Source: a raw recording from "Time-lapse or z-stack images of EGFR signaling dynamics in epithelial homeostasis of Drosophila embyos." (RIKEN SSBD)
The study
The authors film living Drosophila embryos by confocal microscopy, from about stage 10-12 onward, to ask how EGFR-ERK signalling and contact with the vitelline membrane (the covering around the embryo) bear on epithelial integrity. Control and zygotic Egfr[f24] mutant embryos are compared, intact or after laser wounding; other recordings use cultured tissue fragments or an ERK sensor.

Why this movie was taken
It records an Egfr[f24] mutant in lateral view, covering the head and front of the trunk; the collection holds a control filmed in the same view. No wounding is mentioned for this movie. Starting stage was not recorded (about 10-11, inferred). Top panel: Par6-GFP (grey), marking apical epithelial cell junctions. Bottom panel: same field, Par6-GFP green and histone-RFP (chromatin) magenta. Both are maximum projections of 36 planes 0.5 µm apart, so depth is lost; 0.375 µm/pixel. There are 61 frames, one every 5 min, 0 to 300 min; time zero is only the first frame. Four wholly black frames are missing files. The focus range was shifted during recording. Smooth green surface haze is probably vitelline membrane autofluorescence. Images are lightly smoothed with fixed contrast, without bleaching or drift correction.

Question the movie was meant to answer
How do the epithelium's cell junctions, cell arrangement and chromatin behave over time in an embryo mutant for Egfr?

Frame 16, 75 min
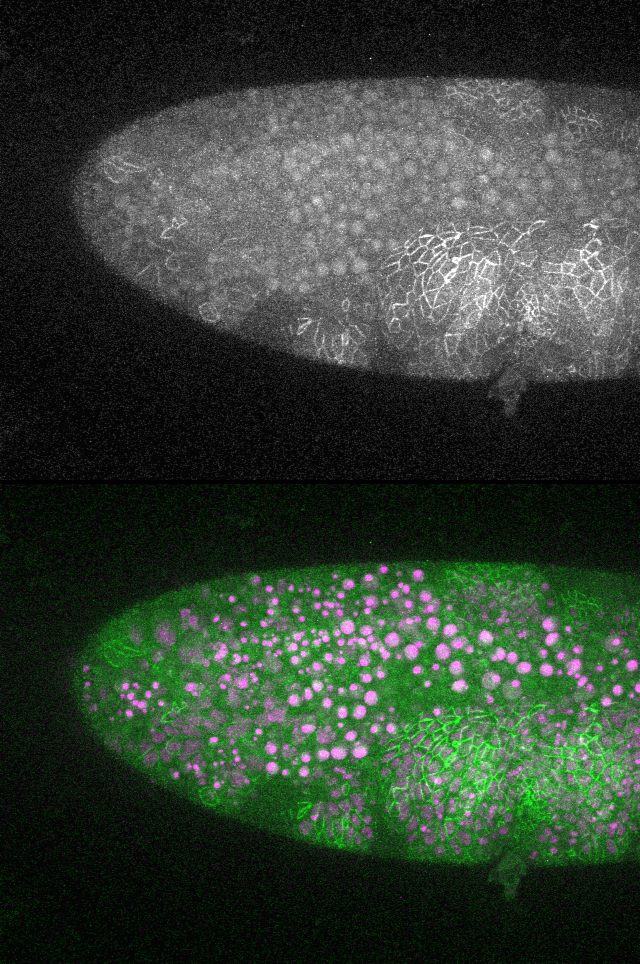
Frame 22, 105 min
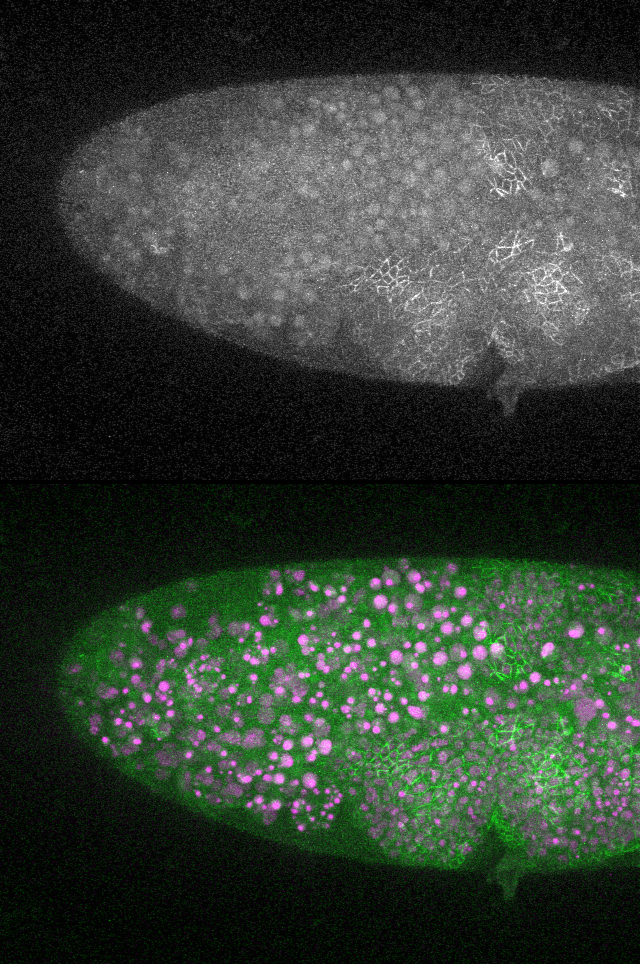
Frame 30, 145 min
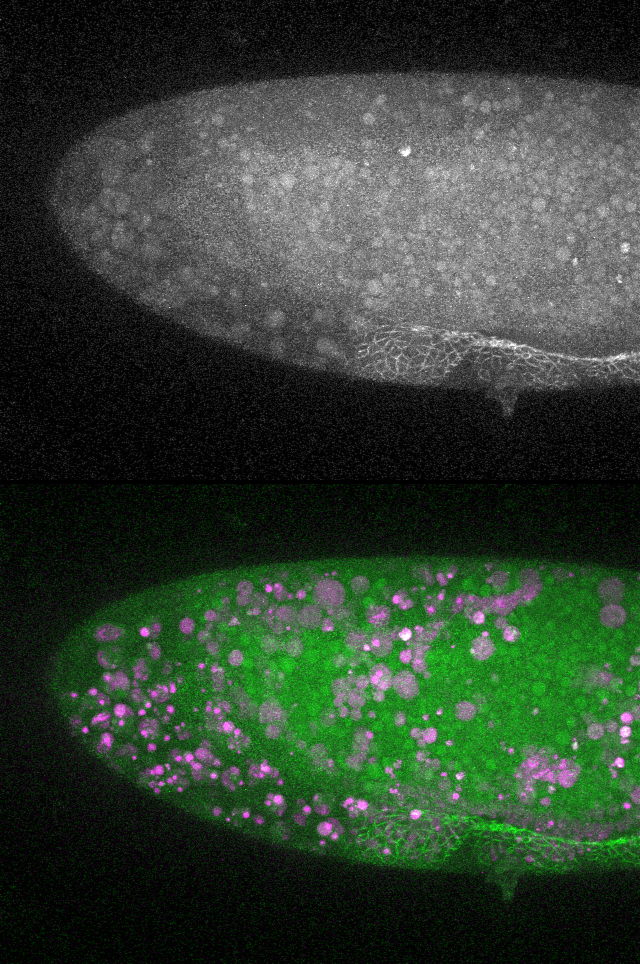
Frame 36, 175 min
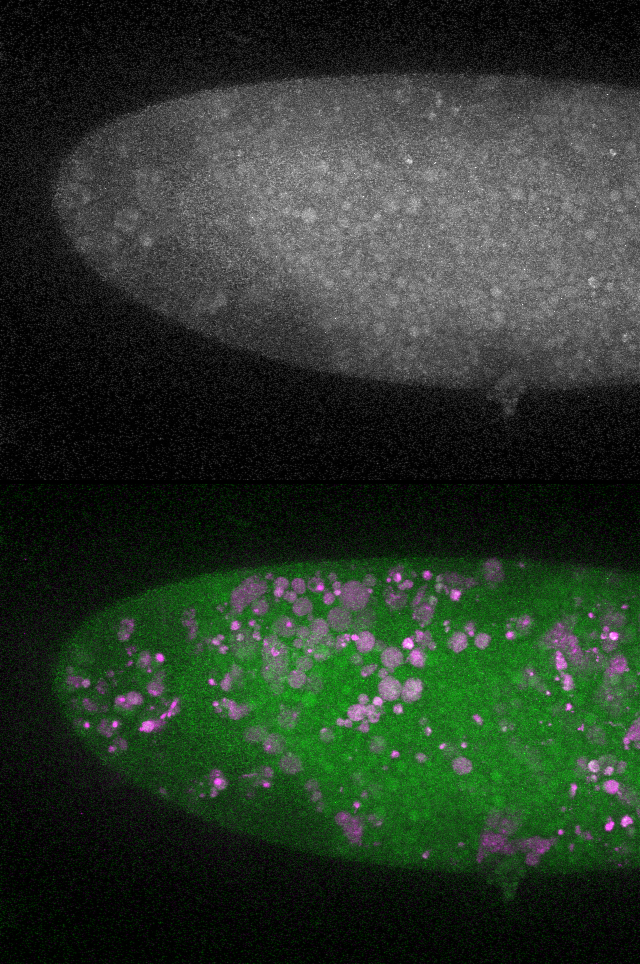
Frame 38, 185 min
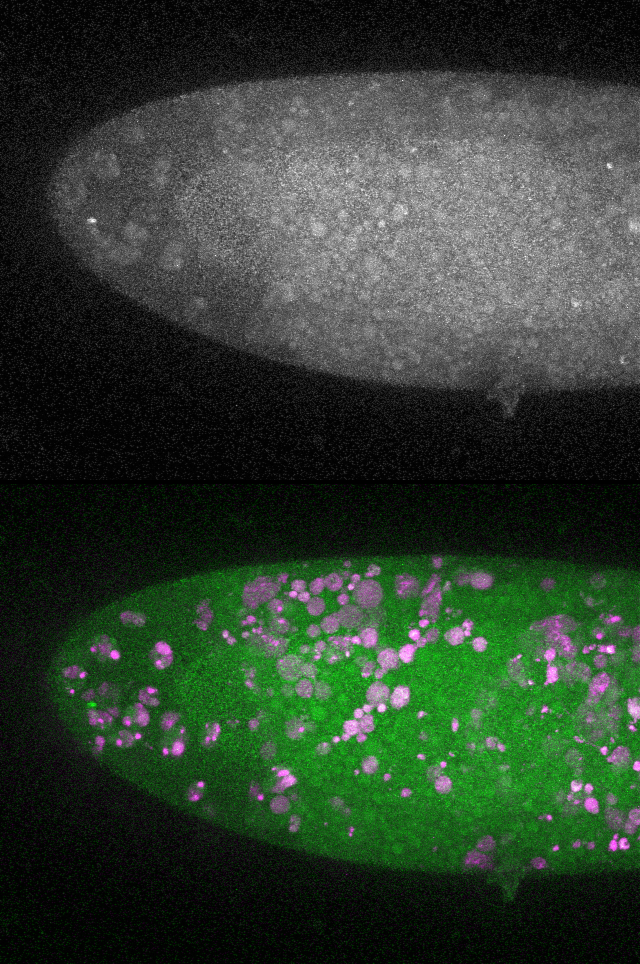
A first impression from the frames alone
A smooth Par6-rich rim forms within about 10 min on an epithelial edge with no visible junctional partner, then sweeps ventrally. At 110 min the trunk border is uneven, with only scattered strong junction clusters. By 120 min it is a continuous, bright rim of elongated outlines spanning both lobes, and it then moves ventrally at about 1 µm/min until it leaves view around 160 min. The control's similar rim borders an amnioserosa and sinks at about 0.4 µm/min. Here no Par6 mesh is resolved dorsal to the rim, so it may form without an amnioserosa to join. This could be a wound-like contractile edge, or passive recoil of a sheet whose restraint has gone. The rim's smoothness and fast onset suggest active assembly, but tension was not measured and the edge could also be curling.

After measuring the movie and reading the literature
Skin sheets part as a smooth rim appears
In one fly embryo lacking EGFR, two facing sheets of skin with no detectable membrane between them began moving apart, and over the next 5 to 20 minutes the edge of the lower sheet became straighter and brighter while the whole sheet slid out of view.

What cannot be settled comes first. No myosin, actin, recoil or optical-section data exist here, and there is one mutant embryo, so cause is untested.

The first reader saw a smooth, Par6-rich rim form on the dorsal border of the remaining trunk epithelium of an Egfr mutant and sweep ventrally. The rim is real. It is continuous from 120 min, moves at 0.92 µm/min, and reaches the lower silhouette at about 160 min. The border becomes smoother and its contrast over the neighbouring mesh rises from 0.7-0.9 to 1.1-1.9, in 4 of 5 bands along its length. No Par6 network is detected beyond it in 5 of 5 frames, by a filter that finds the control's amnioserosa in 7 of 7.

Several measurements weaken the sudden-birth story. The same border had similar absolute contrast at 35-75 min, faded at 90-105 min together with the mesh beneath it, and then returned. Maximum projection also matters: the control's rim gains contrast as it nears the curved flank, and at similar positions the mutant's is initially no stronger. Projection or refocusing could therefore have produced part of the brightening. Neither can produce two sheets moving in opposite directions.

That motion is the main addition. From 100 min the lower sheet moves down (46 of 52 patches) while an upper epithelium moves up (21 of 25); at 110 min the counts are 49 of 50 and 23 of 25, and matching to an unrelated frame gives no upward matches. Rolling or drift is excluded. Tissue far below the rim moves with it, so the rim is not being dragged alone. As the gap widens, nuclear signal within it falls and smooth green signal rises, which I infer is exposed yolk.

Timing is suggestive, not decisive. Rim contrast rises 5-10 min after divergence on the right and nearer 20 min after it on the left. Rim shortening along the body axis is small and inconsistent, and a contracting purse-string would be expected to narrow a hole. I favour sheets retracting after the amnioserosa has gone, with the margin straightening as they do. An active cable may contribute: Egfr mutants are reported to over-express myosin II transcript in the dorsal-most cells.

The source paper, PMC10108703, reports early amnioserosa loss and head collapse in this view and retained thoracic ectoderm; the passages read do not mention the rim or later retraction. The nearest opened result, PMC3620322, reports amnioserosa loss and a jagged fixed leading edge. What is left as new is a modest live description of one known kind of failure.

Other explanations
1. Active wound-like or leading-edge actomyosin cable (about 35% that it contributes; can coexist with retraction). For: smoothing and selective contrast in 4/5 bands; rim rise within 5-20 min of divergence; Egfr mutants reported to over-express zip (myosin II) in dorsal-most epidermal cells. Small AP shortening occurs in some intervals (-0.020, -0.024, -0.026 per 5 min, intervals excluding zero). Against: other intervals after 115 min are indistinguishable from zero or barely so, and the edge moves away from the gap. No myosin or recoil data.
2. Projection, edge-on view or curling (contributes about 50%; sole cause about 15%). For: control ratio also rises 1.26 to 1.86 as its rim nears the flank, and at similar position the mutant ratio is not higher (1.13 at y 285, 1.25 at y 297). Against: cells remain resolved beneath the rim and smoothing starts away from the flank.
3. Focus/visibility recovery (contributes to apparent onset, about 40%; not to opposite motion). For: mesh and rim both dip at 90-105 min. Against: ratio and smoothness exceed the 35-75 min state.
4. Embryo roll or drift (<5%). Against: sheets move oppositely; the outside debris stays put.
5. Normal ventral shift (<10%). For: the control rim also sinks. Against: control sheet medians reach at most 7 px/5 min ventrally, with amnioserosa attached.

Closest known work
Nearest: PMC3620322 (Shen et al. 2013, opened): Egfr mutants with E-cadherin-GFP lose the amnioserosa before germ-band retraction and over-express zip in dorsal-most cells; fixed mutant leading edge described as jagged with uneven cells. Left as new: in one live mutant, measured divergence of two sheets with a straightening lower margin and no detectable Par6 mesh beyond it. The smooth/jagged contrast is not a contradiction: different allele, stage, marker, and their stained embryos may have kept amnioserosa. PMC10108703 (opened): same dataset, same amnioserosa loss and head collapse; no rim or trunk-sheet retraction in the passages read. PMC5495517 (passages opened): Egfr/JNK in dorsal closure; nothing on a free edge in those passages. PMC9148979 (search abstract only): lateral epidermis counteracts amnioserosa pull. PMC4309897 (search abstract only): contractile edge cables over non-adherent gaps, which close rather than open.

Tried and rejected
Hessian detector for amnioserosa junctions failed to find the control tissue and was discarded, replaced by an oriented line filter. Upper-sheet flow after 120 min is scattered (7/26 patches up at 120 min), not used. AP strain for frames 22-23 (-0.147, interval -0.224 to 0.001, n=25) not used. Border path sometimes jumps below the true edge (frames 16, 17), so early roughness is approximate. Late yolk frames gave 55 spurious matches at the looser threshold 0.4; at 0.45 the unrelated-frame null accepts 0-2 upper and 0-8 lower patches. Dense patches overlap and are not independent; non-overlapping counts are few. Summed ridge signal of the strip fell 627 to 285 while the rim's rose 127 to 249 (110-150 min), compatible with compaction but confounded by the strip leaving view. My earlier claim of a uniform 10-20 min lag was withdrawn after the band test.

